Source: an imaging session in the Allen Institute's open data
# A volley and a pause: what 398 synaptic sites tell one neuron in visual cortex

For the total input to the neuron described here, the largest thing a moving pattern does is stop. While stripes drift across the screen, its excitatory input runs only a little above its usual level. A tenth of a second after they vanish, glutamate release drops across the dendritic tree, including at synapses that had ignored the stripes. The start of the pattern is marked by a brief volley from a minority of synapses, mostly on the basal dendrites. That volley is the one moment when the cell's own firing clearly follows the screen. In between, its synapses carry a good description of the stimulus, little of which shows in its detectable output.

## The cell and the experiment

Pyramidal neurons in the upper layers of visual cortex collect thousands of excitatory synapses on two sets of dendrites. From other work, the basal dendrites around the cell body receive mainly input from layer 4 and from neighbouring cells. The apical dendrites, which climb towards the surface, also receive feedback from other cortical areas and input from the thalamus (summarised in Nature Communications, 2019, PMC6879601).

This cell lay 104 µm deep in the left visual cortex of a 110-day-old male wild-type mouse. Its depth and shape suggest a pyramidal neuron at the very top of layer 2/3. It carried iGluSnFR4f, a surface sensor that brightens when glutamate lands on it and can detect single vesicles (Nature Methods, 2025, PMC12904790). A fast two-photon microscope followed 276 release sites on basal dendrites and, simultaneously, 122 on apical dendrites 63 µm deep. Each site is probably about one synapse, and some may belong to labelled neighbours whose dendrites cross the field. A red calcium sensor in the cell body reported the cell's output.

For 24 minutes the head-fixed mouse watched full-screen gratings drifting at two cycles per second, each shown for 2 s with a 1 s gap. Eight directions and a blank each appeared 50 times. Running and pupil size were not available, so the only guide to behaviour is the shaking of the brain, judged from flicker in the cell body's brightness.

Glutamate signals below are changes in a site's brightness, as a percentage of its average, with standard errors across trials. That average includes the sensor's resting glow, so the percentages understate changes in release. All measurements come from this one cell in one mouse.

## Input pauses when the grating ends

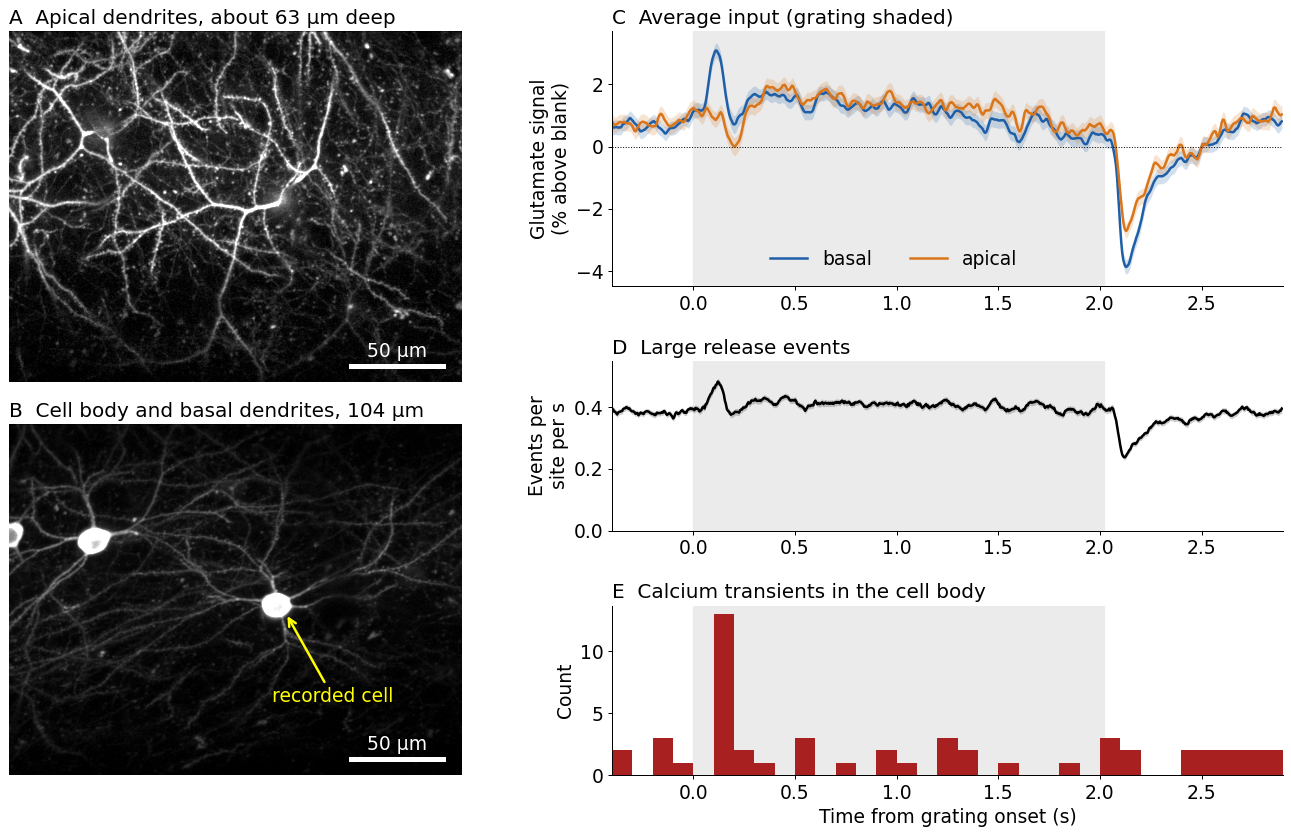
The synapses were busy without any grating. During blanks the average site produced 0.36 large release events per second, counting only those that stood well clear of the noise. Gratings raised this to 0.41. The average glutamate signal during a grating was 1.2% above that during blanks, and only 0.5% above its level just before the grating began.

The end of the grating had a much larger effect (panels C and D). Glutamate began to fall about 60 ms after the stripes disappeared and reached its lowest point at 105 ms. It was halfway back by about 210 ms and recovered within 0.6 s. Around the trough the signal was 3.5 ± 0.2% lower than at the end of the grating, and 3.0% below the blank level. Large release events fell by a third, from 0.39 to 0.26 per second.

The pause was partial but widespread. It followed all eight directions, and input fell on 86% of individual presentations. Release dropped significantly at 271 of the 398 sites and rose at only 17. Basal sites fell by 3.8% and apical sites by 2.9%. The pause was more than responses ending, because 124 sites with no detectable sustained response to gratings fell by 3.1%. Even sites that the gratings had already suppressed fell further.

An optical artefact is unlikely. Nothing happened at the end of blanks (−0.1 ± 0.4%). Stray screen light would vanish at once and stay away, whereas the pause began late and recovered by itself. It was too quick for a change in blood flow. The brain shook no more at that moment, and the pause was deepest when the tissue was steadiest.

The sensor reports what other neurons release, so the pause suggests that much of the network feeding this cell briefly quietens. One explanation is that during a grating, extra drive from the eye is nearly cancelled by inhibition and adaptation. When the drive stops, those brakes outlast it. On this reading the small sustained response hides two large opposing forces. Alternatively, the disappearance of the stripes may itself trigger a wave of inhibition. Inhibition was not measured, so both remain possible.

## The onset volley comes from a minority of basal synapses

The two dendritic trees heard the start of a grating differently. Basal input began rising about 70 ms after onset, peaked at 110 ms and was back to its starting level by 200 ms. Between 70 and 160 ms it rose by 2.0 ± 0.2%. Apical input changed by only 0.2 ± 0.2%. Over the whole two seconds, however, both trees gained the same 1.2% over blanks. They differed in timing rather than in amount.

Release rose significantly at 81 of the 276 basal sites and fell at 43, while the median site barely moved, at 0.3%. The strongest tenth, chosen on half the trials, rose by about 18% on the other half. These 28 sites supplied about 60% of all the increases, or 90% of the net rise once the decreases are subtracted. No basal branch clearly stood out from the others.

The apical tree was not deaf to onset. Release rose significantly at 22 of its sites, but fell at 32, and the changes cancelled. Strong early responses, above 10%, occurred at 10% of basal sites and 5% of apical sites. The contrast between the trees therefore rests on a few dozen synapses, and on an apical sample of which 60% lay along one stretch of dendrite.

The pattern fits the known wiring. The fast basal synapses could be the feedforward input from layer 4, arriving before local inhibition takes hold. That identification is a guess from timing and position, since the axons were not traced.

## The cell fires with the volley and shows no clear preferred direction

The cell body produced 54 clear calcium transients in the whole session, a little over two a minute. They rose quickly and fell by half in about 220 ms. They probably mark bursts of spikes. The calcium signal was weak and single spikes may well have gone unseen, so the cell may be less quiet than it looks.

Thirteen of the 54 began between 100 and 200 ms after a grating appeared, where chance would put 1.5 (panel E). No such pile-up occurred at any delay in 10,000 random jitterings of their times. The rate in that window was 0.33 per second, against 0.03 for the rest of the grating and 0.03 at all other times. The cell was thus about ten times more likely to respond just after the basal volley, although it still did so on only 3% of presentations. The volley was not detectably larger on those presentations, so the link rests on timing alone.

The onset transients were spread over six of the eight directions, and the calcium signal showed no significant direction preference (p = 0.46). With so few events, tuning could have been missed. The cell might also have answered well to a smaller or different stimulus.

The summed input was a poor guide to when the cell would fire. In the 150 ms before a transient it stood 1.3 ± 0.6% above average, compared with 0.1% at other moments with similar tissue movement. But it was that high for a third of the session. Firing probably depends on which synapses act together and on how much inhibition they meet. Most of the cell's synapses were also out of view.

## When the brain is steady, onset brings a second pause

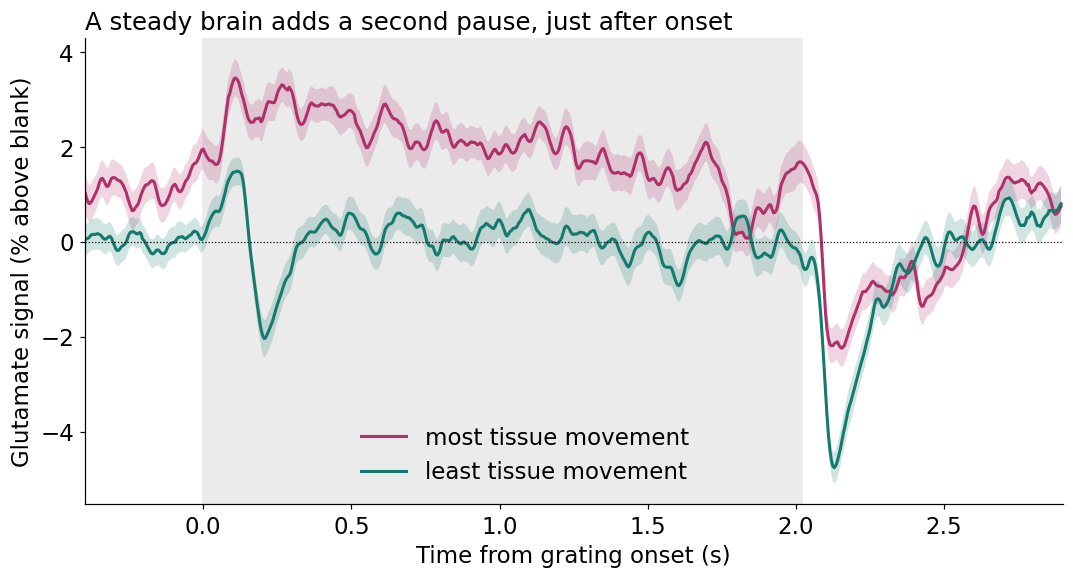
The brain shook most in the first and last few minutes and was steadier in between. Shaking probably reflects running or fidgeting. Trials can be divided by how much the tissue moved in the second before the grating.

In the steadiest third, the onset volley was followed by a shallower version of the offset pause. About 200 ms after onset, input was 1.7 ± 0.3% below its starting level. It then settled close to the blank level for the rest of the grating. In the shakiest third the same moment brought a rise of 1.9 ± 0.4%, largest late in the session, and input stayed raised. Blanks produced neither effect. The offset pause survived in both states, at 4.1% when steady and 3.0% when shaking.

Movement also went with about 2% more signal during gratings. The difference was about 1% just before them and undetectable during the few blanks (0.0 ± 0.9%), so it may be partly a stronger visual response rather than a constant background. The tuned part of the input did not grow, and if anything shrank. The difference between a tuned site's preferred direction and those at right angles was 7.6 ± 0.6% in steady trials and 5.8 ± 0.5% in shaky ones.

Shaking can itself alter measured brightness, so these differences deserve caution. It is harder for shaking to explain a precisely timed trough that appears when the tissue is steadiest. Slow drift does not explain it either, because steady trials showed the same trough in both halves of the session. The trough's link to movement was weaker among trials within the same half minute (correlation 0.14, against 0.34 overall), which points to a state lasting minutes.

Arousal and locomotion are known to make mouse visual cortex more continuously active. A plausible reading is that the resting network answers any abrupt change by briefly quietening, whereas the aroused network rides through the onset.

## Selective synapses add up to a weak, biased total

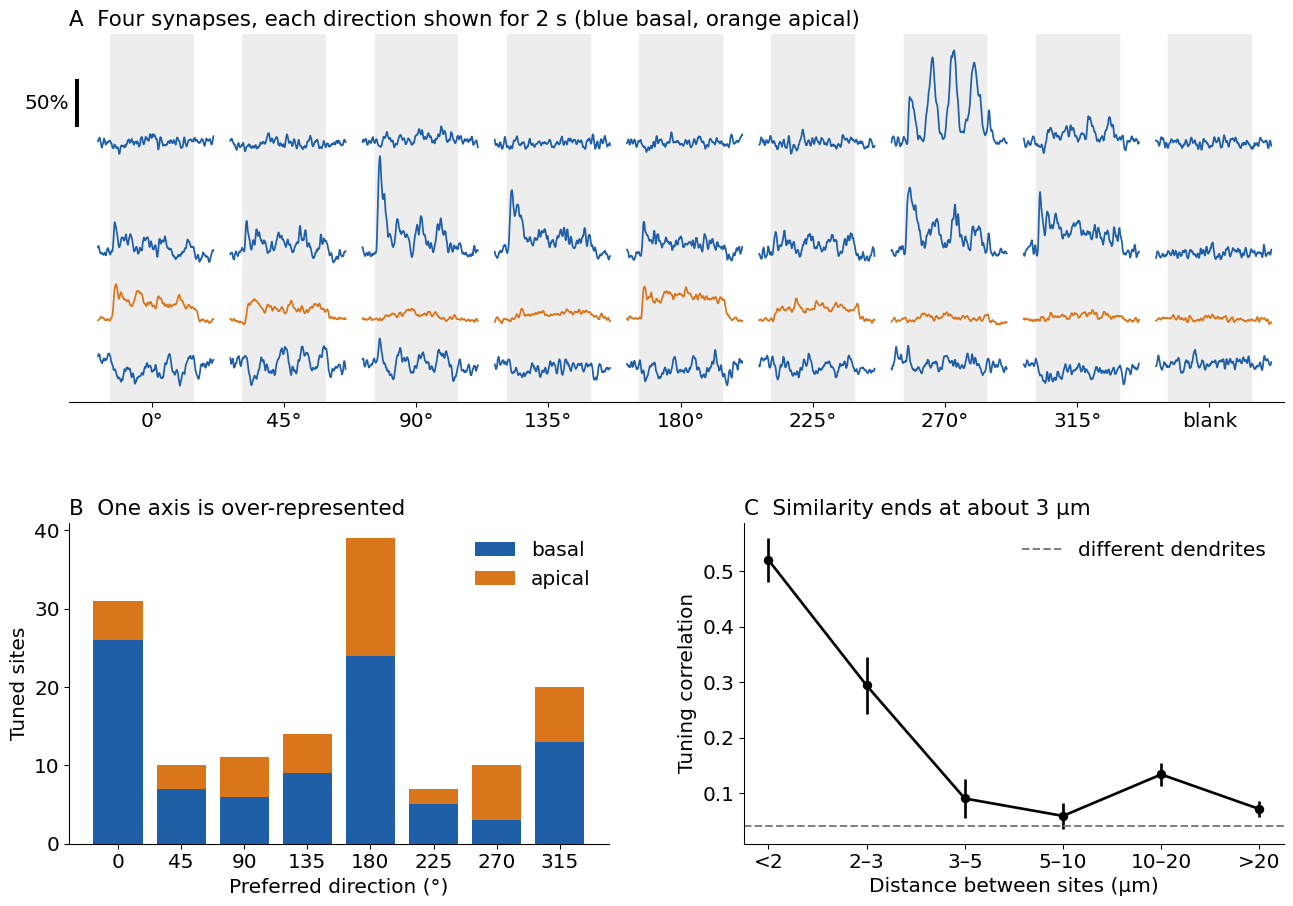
Individual synapses were far more informative than their sum. Release depended on direction at 142 sites, or 36%, while shuffled trials typically gave none. Tuned sites made up 34% of the basal sample and 40% of the apical one. Their preferred direction raised the signal by 7% on average in held-out trials, and by up to 46%.

They were also varied (panel A). One pulsed with every passing stripe for essentially one direction. Another gave a sharp onset burst, another a steady plateau for two opposite directions, and another was mainly suppressed. A third of all sites followed the two-per-second rhythm of the stripes, as the classical simple cells of visual cortex do. They did so at different phases, so little rhythm survived in the total.

The pattern across sites identified which of the eight directions had been shown on 72% of held-out trials, against a chance level of 12.5%. The summed input managed 12%. Stimulus identity explained only 6% of the trial-to-trial variance of that sum. Much of the rest was a slow fluctuation common to both trees, whose totals correlated at 0.72.

Averaged over trials, however, the total had a preference. The two directions on the 0–180° axis raised it by 2.0%, against 0.6% for the axis at right angles. Seventy of the 142 tuned sites, or 49%, preferred the 0–180° axis, twice an even share (panel B). With the signal common to all sites removed, 44% of them still did. The bias could reflect this cell's choice of partners or the surrounding network. The cell body gave no clear sign of inheriting it: only 8 of its 33 transients during gratings fell on that axis, although about half of the few onset transients did.

Tuned input adapted little. Preferred responses in the four successive half-seconds of a grating were 6.7%, 8.0%, 7.4% and 6.1%, and they showed no trend over the session. The volley synapses behaved quite differently. The 28 strongest fell from 18% at onset to about 1% after the first half second, averaged over directions. The cell thus receives both a lasting tuned signal and a fleeting onset signal, and its detectable firing shares the time course of the second.

## Neighbours are mostly strangers, but a few distant sites act as twins

Tuned sites less than 2 µm apart had similar tuning, with a correlation of 0.52 across separate trials (panel C). This fell to 0.29 at 2–3 µm and 0.09 at 3–5 µm, close to the 0.04 between different dendrites. Sites 3–10 µm apart were no more alike than shuffled pairs, and whole branches showed only a faint shared preference.

The short-range likeness need not be clustering. At that scale two sites can share light, or glutamate from one terminal. A largely intermingled arrangement agrees with earlier work on orientation in mouse visual cortex (see PMC12904790).

A few distant sites were exceptions. Of nearly 78,000 pairs at least 5 µm apart, 14 had fast fluctuations that correlated above 0.15 once the stimulus and the common signal were discounted. They involved 19 sites and were also tuned alike, with a median correlation of 0.66 across separate trials, against zero for other distant pairs. In the strongest pair, 14 µm apart, 40–54% of the large events at one site came within 20 ms of an event at the other, against 4–7% by chance. Four apical sites up to 46 µm apart formed one group, and one basal pair spanned 153 µm.

Twelve of the 14 pairs stayed clearly correlated when the brain was steady. The simplest guess is that single axons make several contacts within these dendrites, each releasing on only some spikes. Tightly synchronised presynaptic cells would look the same.

## One synapse answers only the blank

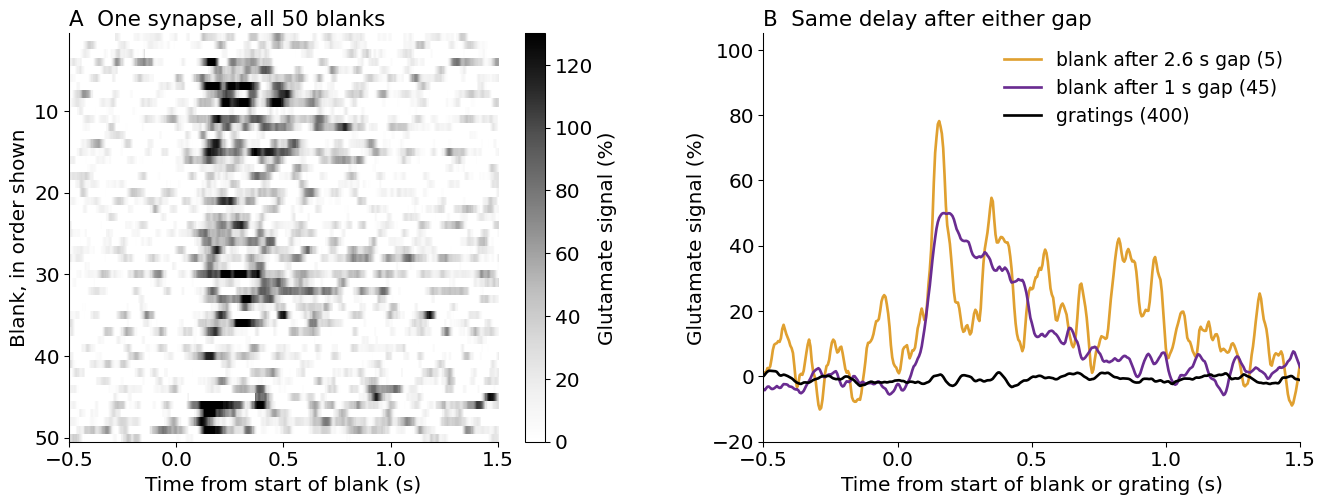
One basal site, about 15 µm from the centre of the cell body, ignored all eight gratings and responded strongly to the blank. Between 0.1 and 0.6 s after a blank began, its signal rose by 33 ± 3%. The same measure for gratings was 0.0 ± 0.5%. On 37 of the 50 blanks it exceeded what 95% of gratings produced. The response reached half its height at 125 ms and persisted throughout the session. The only other site with a significant rise lay 1.6 µm away and probably saw the same release.

This looks like a signal that an expected stimulus has failed to arrive. Five blanks came after a gap of 2.6 s instead of the usual 1 s. The synapse responded to four of them, with a rise of 26 ± 9% across all five and an average delay of 130 ms. It was therefore not simply timing the gap since the last grating. But the microscope always restarted about 1.1 s before those blanks, almost the usual gap, so the mouse may still have known when to expect a grating.

A visual cause is simpler. A light sensor shows that its patch of the screen switched on for blanks just as it did for gratings, so the blank was not entirely empty. The presynaptic neuron may detect that small change and be silenced when a large grating accompanies it. Such suppression by the surround is well known in mouse visual cortex. If this guess is right, the cell receives at least one input that reports a small isolated event and says nothing when the whole screen moves.

## What this cell suggests

In this neuron, a grating mostly changed which synapses were active, and raised the overall rate of large release events by only about a seventh. The total moved most at the edges of the stimulus, and with the apparent state of the animal. The cell's visible output coincided with the briefest of these changes, the basal volley. Whether that is typical of cells at the top of layer 2/3, or simply of a cell shown the wrong stimulus, cannot be told from one neuron. The offset pause may be more general, because it was shared by hundreds of inputs that must come from many different cells.

